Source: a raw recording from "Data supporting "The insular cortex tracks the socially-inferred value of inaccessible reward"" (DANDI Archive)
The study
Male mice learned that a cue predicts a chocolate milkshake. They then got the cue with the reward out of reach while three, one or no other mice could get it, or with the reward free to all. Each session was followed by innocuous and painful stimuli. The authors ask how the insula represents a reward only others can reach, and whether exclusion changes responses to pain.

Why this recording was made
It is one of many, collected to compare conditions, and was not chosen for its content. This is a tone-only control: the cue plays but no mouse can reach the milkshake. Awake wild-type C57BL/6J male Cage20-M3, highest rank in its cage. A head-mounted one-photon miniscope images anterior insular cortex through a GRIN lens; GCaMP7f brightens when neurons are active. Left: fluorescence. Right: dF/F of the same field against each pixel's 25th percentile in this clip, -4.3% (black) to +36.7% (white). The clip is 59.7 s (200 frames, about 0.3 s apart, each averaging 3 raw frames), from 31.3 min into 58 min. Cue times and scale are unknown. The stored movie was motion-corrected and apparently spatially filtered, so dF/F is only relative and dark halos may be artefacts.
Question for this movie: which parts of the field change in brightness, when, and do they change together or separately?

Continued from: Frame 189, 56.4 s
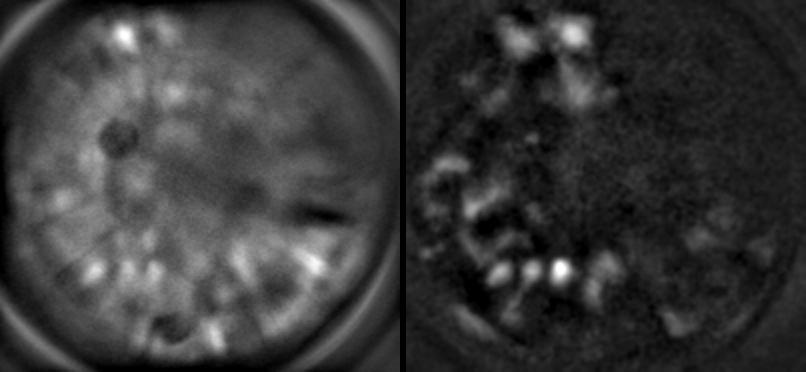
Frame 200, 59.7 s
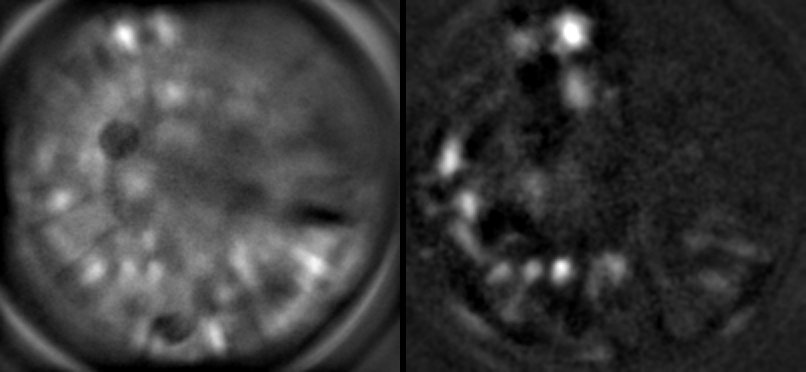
The rim neuron's neighbour fires strongly: its GCaMP7f signal reaches the top of the range by about 57.3 s, peaks near 57.6 s and then eases slightly in raw fluorescence, though it looks flat where the range is exceeded. The patch inward of it condenses over a bright resting spot and follows the same course. It is probably a separate cell rather than the neighbour's dendrites, since it was active at 49 s while the neighbour was quiet, so their joint rise may reflect shared input. The rim neuron itself peaks at about 57.0 s and then fades, with a hollow inward of it that may be filtering around these bright cells.

Near the round shadow, the oblique patch dissolves by 58.2 s, but a compact spot at its outer end strengthens to 59.7 s, also in raw fluorescence, favouring renewed firing. The nearby curved band becomes an elongated spot that nearly doubles after 57.9 s, most simply a cell switching on. A weak interior site appears from about 57.9 s where the largest spot of the first cluster was, so that neuron may be active again.

The interior row declines unevenly, its third cell still brightest. The clip thus ends with separate, partly overlapping activity; synchronous firing across the field never appeared.

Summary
Anterior insular neurons signalled as small, changing groups. Firing admits calcium, which brightens GCaMP7f; the signal fades as calcium is cleared. Most sites rose within a second or two and then took about 4.5 s to halve, so several bursts stay visible at once. The rim neuron was strong at about 0.6–2.4 s, again near 10.5 s and near 45.9 s, with a smaller rise at 57.0 s; between these it sank to rest, which shows as a hollow. A deeper patch peaked at 4.8–7.2 s and overlapped the second rise. Recruitment widened by 16.2 s, then narrowed by 19.2 s to an interior cell and a few other sites. Two adjacent shadow-edge cells surged in turn, near 9.0 and 21.6 s, and activity largely subsided by 28.8 s. A patch among the bright resting cells rose at 30.6–32.1 s, followed by a cell beyond the round shadow at 33.0 s. Two cells of an interior row started near 39 s; from about 48 s the row dominated, its third cell peaking near 55 s, and the rim neuron's neighbour peaked at 57.6 s. Streaks and bands mostly rose fast and faded slowly in place. Measured shifts stayed under about a tenth of a cell's width and explained about 3% of local brightness change, so dendrites and blurred cells are likelier sources than movement.

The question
Brightness changes mostly at compact sites around the rim neuron and round shadow, in the interior row and among the bright resting cells; nearly 40% of the field, mostly the opposite sector, stays near baseline, partly because dim areas are damped. Sites change mainly separately, with partial overlap: compare 0.0, 16.2, 32.1, 47.7 and 59.7 s, where the active set differs each time. Some rise within seconds of each other (14–17, 47.7–49.8 and 53.4–54.9 s), but their later courses often diverge. Across 66 sites and about 175 onsets, no more than nine fell within 1.2 s, no more than expected if sites were independent. A volley of about fifteen sites would have been detected; smaller groups could be missed. The movie answers clearly where and when signal changes, but only partly whether neurons fire together, because blur mixes sources. It cannot link activity to the tone, reward access, rank or pain.

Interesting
First, signals last for seconds. Half-decay was about 4.5 s here, 4.8 s in this mouse's exclusion session and 6.6 s in another mouse, against about 0.28 s for GCaMP7f in fly visual neurons (PMC10060165). Slow calcium handling, the indicator or tapering spikes could cause this; because it recurs across sessions and mice, long brightness alone is weak evidence for persistent firing. I am confident of the duration, less of its cause; simultaneous electrophysiology would test it. The flat tops of the brightest cells are partly display limits.

Second, neighbouring interior cells take partly opposite courses (16.8–19.5 and 50–53 s). They might receive different inputs or share local inhibition, but chance is a strong alternative. Confidence is low; source-separated traces over the whole session, compared with time-shuffled data, would show whether it recurs, and silencing interneurons would test inhibition.

Third, sites go dark when they fall silent. The rim neuron's hollow follows each decline and ends when it or its neighbours fire; beside the brightest resting cell on the opposite side, separate hollows open on its two flanks at different times. A baseline that includes earlier activity explains this simply, with filtering halos adding to it. Unfiltered data and a baseline taken from the whole session would separate the two.

